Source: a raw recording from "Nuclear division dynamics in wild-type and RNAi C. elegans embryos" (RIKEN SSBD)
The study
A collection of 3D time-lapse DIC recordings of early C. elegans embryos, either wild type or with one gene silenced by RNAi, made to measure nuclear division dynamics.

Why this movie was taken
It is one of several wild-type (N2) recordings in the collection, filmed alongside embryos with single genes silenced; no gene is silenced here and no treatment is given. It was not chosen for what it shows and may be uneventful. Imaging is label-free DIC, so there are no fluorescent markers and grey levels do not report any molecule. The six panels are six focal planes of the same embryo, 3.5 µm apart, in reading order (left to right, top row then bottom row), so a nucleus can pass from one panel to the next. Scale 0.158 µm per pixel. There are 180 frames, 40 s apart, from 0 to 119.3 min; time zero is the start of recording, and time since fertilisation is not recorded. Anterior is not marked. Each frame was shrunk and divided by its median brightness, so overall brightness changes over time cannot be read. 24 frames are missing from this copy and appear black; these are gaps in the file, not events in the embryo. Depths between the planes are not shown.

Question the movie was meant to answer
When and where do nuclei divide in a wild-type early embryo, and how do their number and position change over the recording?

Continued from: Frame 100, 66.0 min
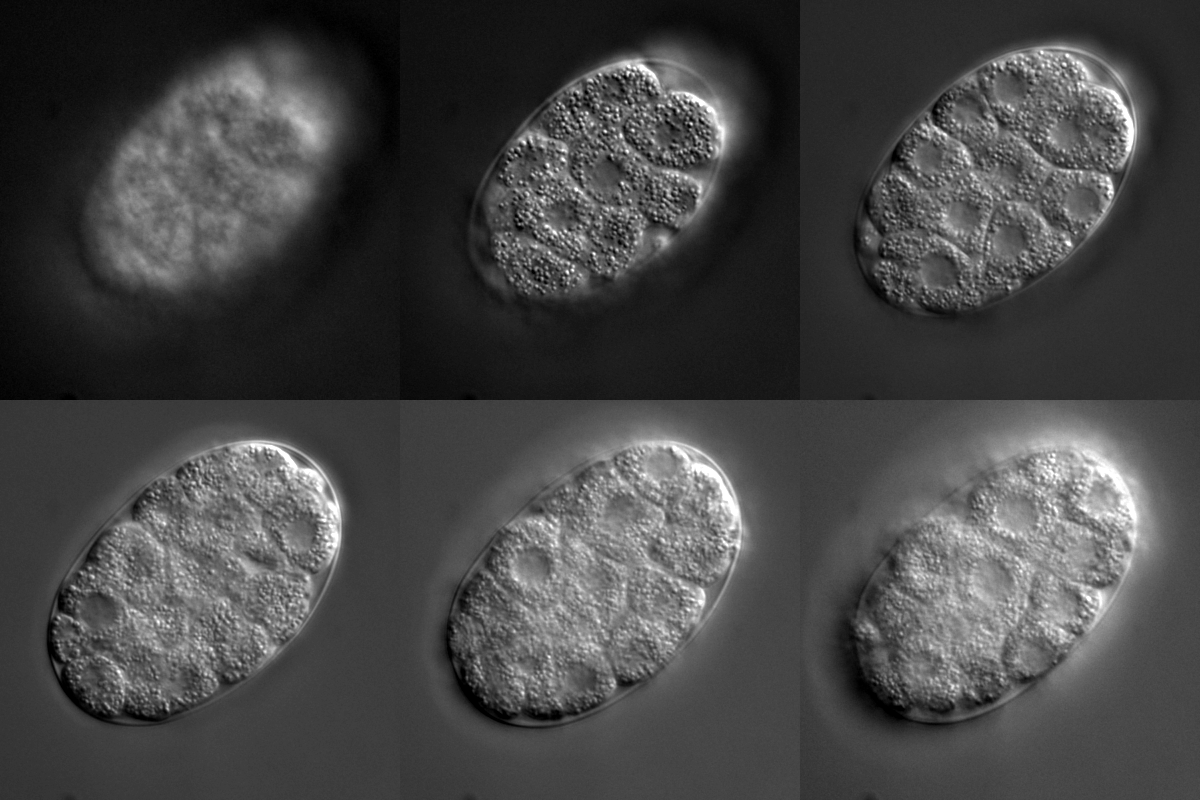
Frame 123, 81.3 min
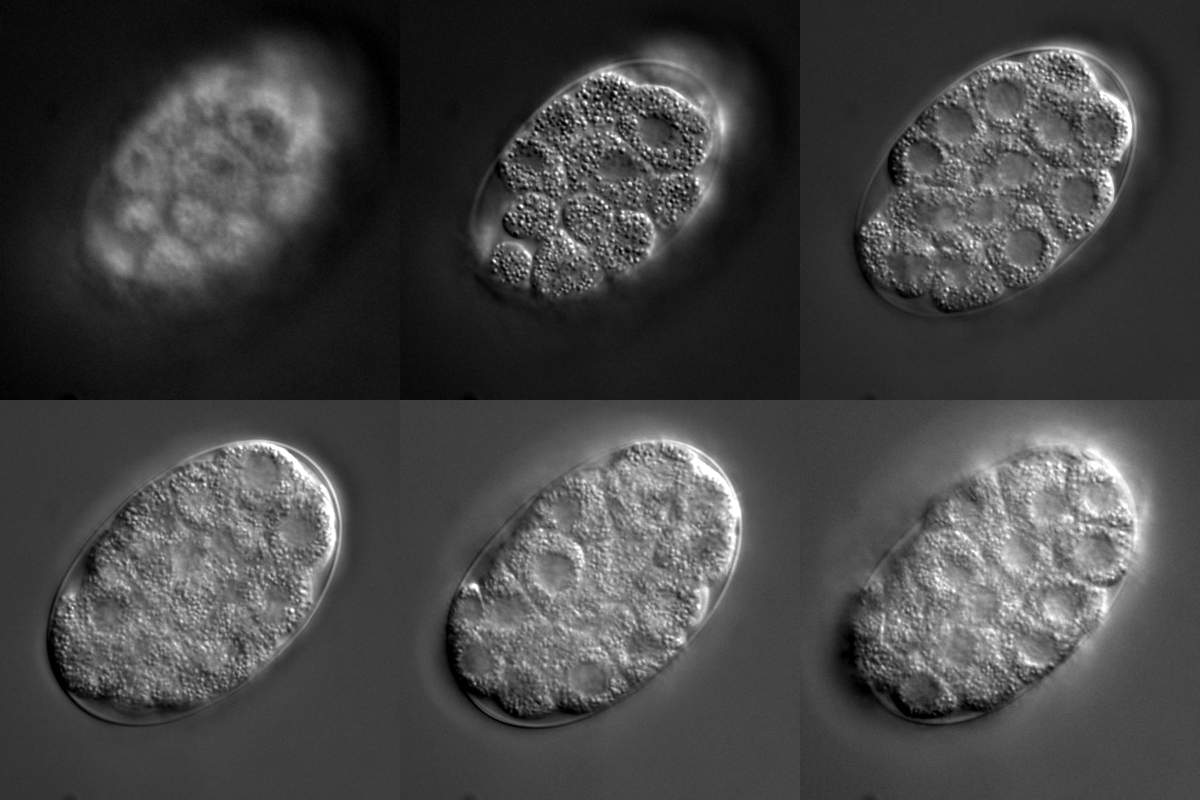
The slower lineages divide while the sixteen AB cells stay in interphase. Two large deep cells lead: their nuclei lose their smooth interiors between about 70.6 and 72.0 min, and smaller cells take their place. Coming about 19 min after MS divided, they fit MSa and MSp. Ca and Cp follow. Their nuclei can be traced in the dorsal posterior from C's division near 57 min; both swell by 76.0-78.6 min and elongate at 79.3-80.0 min, and by 81.3 min a cluster of rounded daughters lies there, giving C's daughters a cycle of about 23 min.

The fifth AB wave has not begun. The large AB nucleus nearest the polar-body end is still round at 81.3 min, as are its dorsal neighbours, although about 20 min have passed since AB cells last entered mitosis, against about 16 min for the whole previous cycle.

At the posterior tip a smaller smooth nucleus is back by 68.0 min, supporting P3's division into D and P4, although I cannot trace both daughters.

Two compact nuclei in the fourth and fifth planes, traceable to the E daughters of about 57 min, stay intact and shift 2-3 µm inward from the flank. They are probably Ea and Ep ingressing, driven by apical actomyosin, but neighbouring divisions could also push them.

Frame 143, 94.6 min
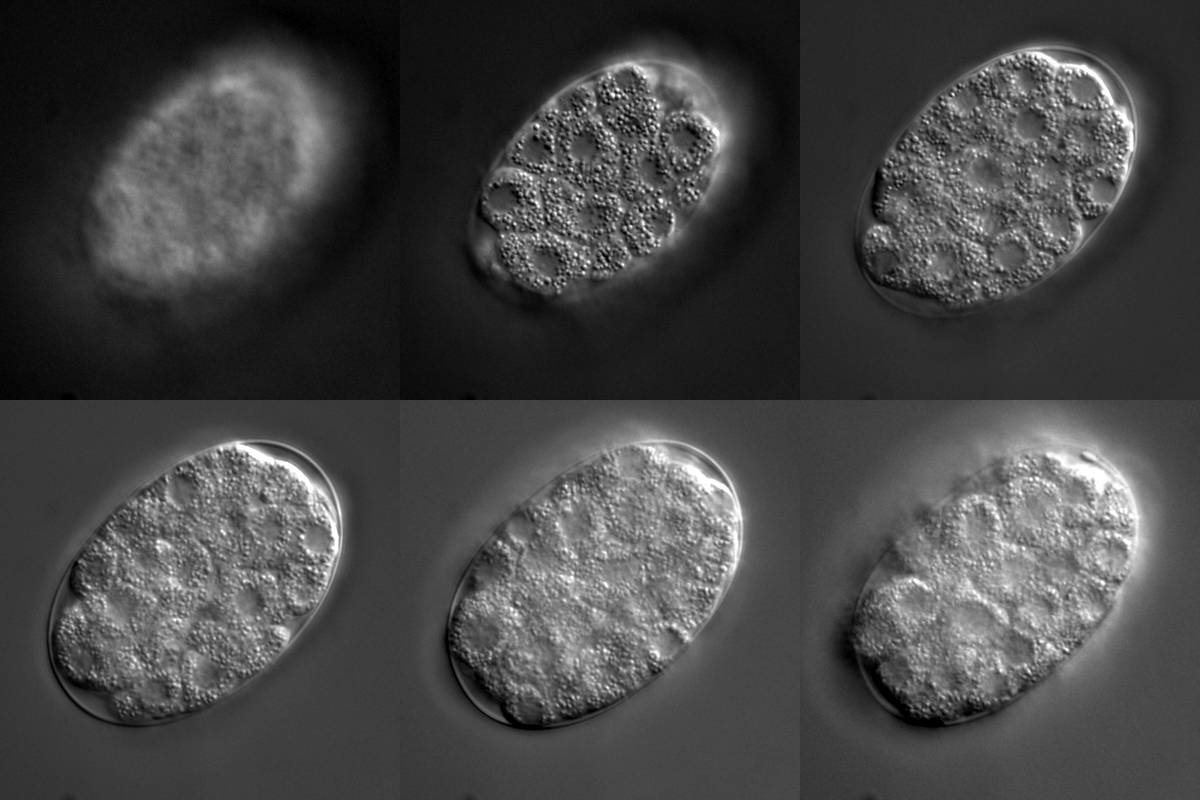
The embryo has now run its fifth AB-lineage division wave, probably taking AB descendants from sixteen toward 32 and the total into the forties, though I cannot count every cell. AB nuclei that were smooth at 82-83 min lose their outlines between about 84 and 87 min, some 24 min after the previous mitotic entry, against 16 min for the cycle before. The wave runs roughly from the polar-body end backward within about 3 min. Clefts open at 85.3-88.0 min as cells round and divide; by 90.0-94.6 min, smaller cells with re-formed nuclei crowd the second and third planes, and the clefts have mostly closed.

The two E-daughter nuclei stay intact through this wave, move about 3-4 µm farther inward, and then both lose their outlines at about 91-93 min, probably dividing. Their cycle of about 40 min since E divided, and their inward path, fit Ea and Ep: in other embryos these cells take 40-42 min, against 22-24 min for MSa and MSp, and are the first to ingress (PMC4152275). That study links the delay to WEE-1.1, which nothing here reports.

One rounded flank cell in the sixth plane, conspicuous from 86.0 min, keeps its nucleus and remains beside a persistent cleft.

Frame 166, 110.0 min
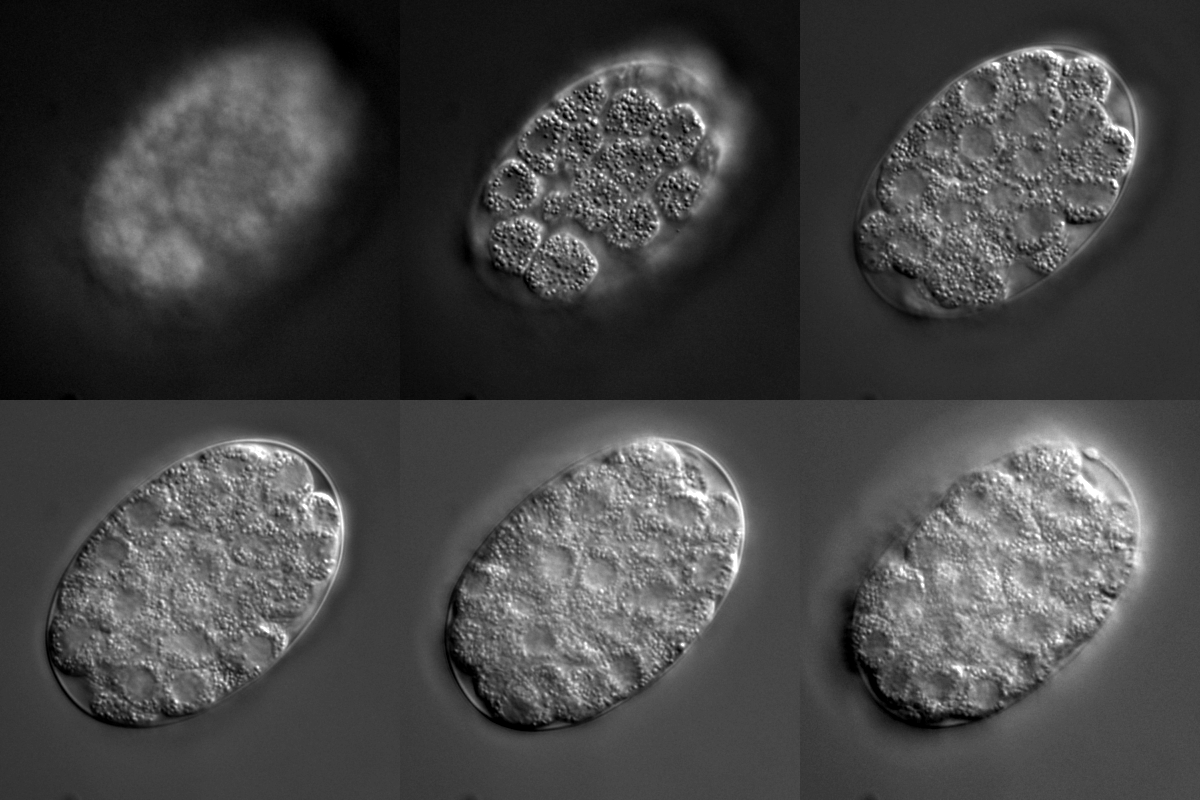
The embryo has passed through the quiet interphase after its fifth AB wave, and its superficial cells are now probably entering the sixth. Through 104.6 min, most cells in the second and third planes keep smooth nuclei. By 110.0 min many in the second plane are rounded and granular without a clear nucleus, and wide clefts separate them, consistent with envelope breakdown and mitotic rounding. Nuclei remain smooth in the third plane, so entry is staggered. The gap of about 25 min since the fifth wave's mitotic entry resembles the one before it, so AB cycles remain slower than the early 14-16 min ones.

Deep central cells divided earlier: in the sixth plane their large clear areas elongate or become irregular at 97.3 min and give way to smaller compartments by 102.6 min. Their timing fits MS granddaughters, though E descendants are possible.

A dorsal posterior cell also divides. Its nucleus is intact to 106.6 min and elongates at 107.3 min, and by 108.6-110.0 min two rounded cells abut where it lay. It occupies Cp's former territory about 28 min after Cp divided, so it is probably a granddaughter of C. Two adjacent nuclei inside the fifth plane could be internalised E cells, but their ancestry is unconfirmed.

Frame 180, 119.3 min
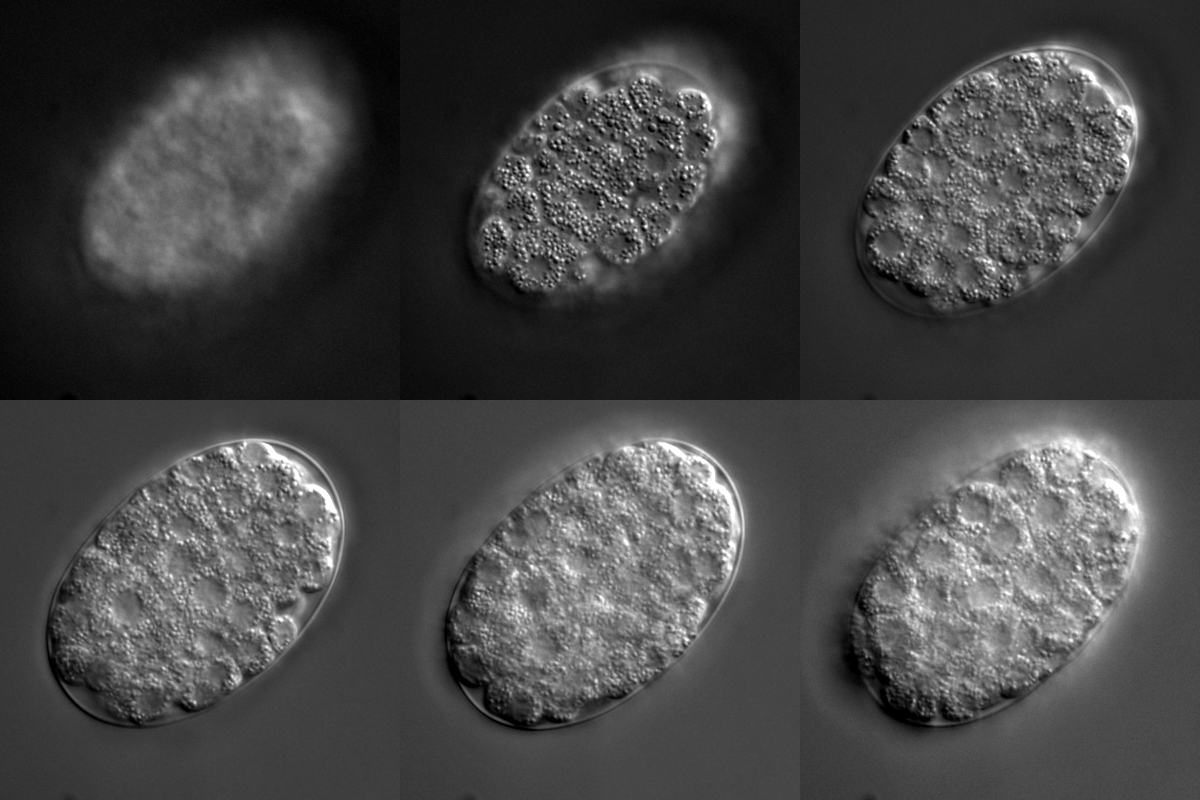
The embryo has carried most of its visible superficial cells through the mitotic wave suspected at 110.0 min, probably the sixth AB wave, taking AB descendants from 32 toward 64. Third-plane nuclei that were smooth at 110.0 min lose their outlines by 110.6-114.0 min, so entry spreads over about 4 min. In the second plane, rounded cells stretch at 111.3 min and give way to more numerous, smaller cells by 113.3-114.6 min. Several re-form nuclei by 116.0 min, and clefts narrow by 119.3 min as cortical tension probably relaxes and adhesion returns. The total may be approaching 90, but overlap prevents a count.

At the posterior tip, the larger of the two abutting cells rebuilds a round nucleus by about 113-116 min without splitting again, so the division there is complete; C-lineage origin remains probable rather than proven.

The paired nuclei inside the fifth plane last until at least 113.3 min. Two distinct central nuclei in the fourth plane at 119.3 min could be the same pair, consistent with slow-cycling internal E cells, but could be others. The recording ends with rapid cleavage continuing and no visible body elongation.

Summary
The embryo partitions a fixed volume of cytoplasm through rapid cleavages. Unequal divisions and lineage-specific clocks make its cells different in size and timing. Paired pronuclei (0 min) gave way to a first mitosis that separated AB from the smaller P1 by 8.0 min. AB began furrowing at 17.3-18.0 min and P1 at about 20.7 min, giving four cells by 21.3 min. AB descendants then divided in near-synchronous waves at about 32, 46, 62, 86 and 112 min. EMS (35.3 min) and P2 (about 39 min) followed the second AB division; MS, E and C divided at about 52-58 min and P3 probably at about 64-67 min. Between the fourth and fifth AB waves, the MS daughters (about 72 min) and then the C daughters (about 80 min) divided. Two E daughters kept intact nuclei and moved inward until about 92 min.

In each cycle nuclei re-formed, enlarged and lost their edges as cells rounded and stretched; afterwards clefts closed, probably as tension relaxed and adhesion returned. Spindle elongation inside the rigid shell probably pushed cells into the diamond. PAR polarity, known from other work, would explain the unequal divisions and AB's lead, but no molecule is visible here.

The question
The movie answers partly: clearly to about eight cells, progressively less well afterwards. Nuclei go from two pronuclei (0 min) to two daughter nuclei (10.0-15.3 min), then four (26.7 min). The embryo has eight cells by 41.3 min, though P3's nucleus is unclear until 46.0 min. It has probably twelve cells by 49.3 min, fifteen by 58.0 min, 23-24 by 66.0 min, the forties by 94.6 min and nearly 90 at 119.3 min; the later numbers are inferred from waves, not counted.

Nuclei begin along the long axis, form a tilted diamond at four cells, then spread through depth and crowd the embryo. Overlap, missing frames, limited planes and embryo roll prevent complete tracking. P3's nucleus broke down and a smaller one re-formed, but both daughters were not traced.

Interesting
1. AB cycles lengthen in a step. Intervals between waves are about 14, 14, 16, 24 and 26 min, with the jump falling between sixteen and 32 AB cells. Falling cell volume, a depleted maternal factor or checkpoint activity could cause this. I am confident of the step, less of its exact size. Histone and membrane markers could relate cycle length to cell volume, with and without CHK-1.

2. The contents probably roll about the long axis around 36-46 min, as ABar's nucleus rises while ABal's sinks and E leaves shallower planes. Chiral cortical flow or spindle pushing within the shell could drive it. I am moderately sure of the roll, not its cause. Tracking nuclei against shell marks, with flow perturbed or compression varied, would test this.

3. Two compact nuclei traceable to E's daughters stay intact from about 57 to 91 min, through the MS, C and AB divisions around them, while shifting about 5-6 µm inward. Their cycle of about 40 min matches Ea and Ep in other embryos, which slow through WEE-1.1 and ingress first (PMC4152275). I am fairly confident of their identity, less that they move actively. An end-1 or elt-2 reporter with myosin imaging would test this.

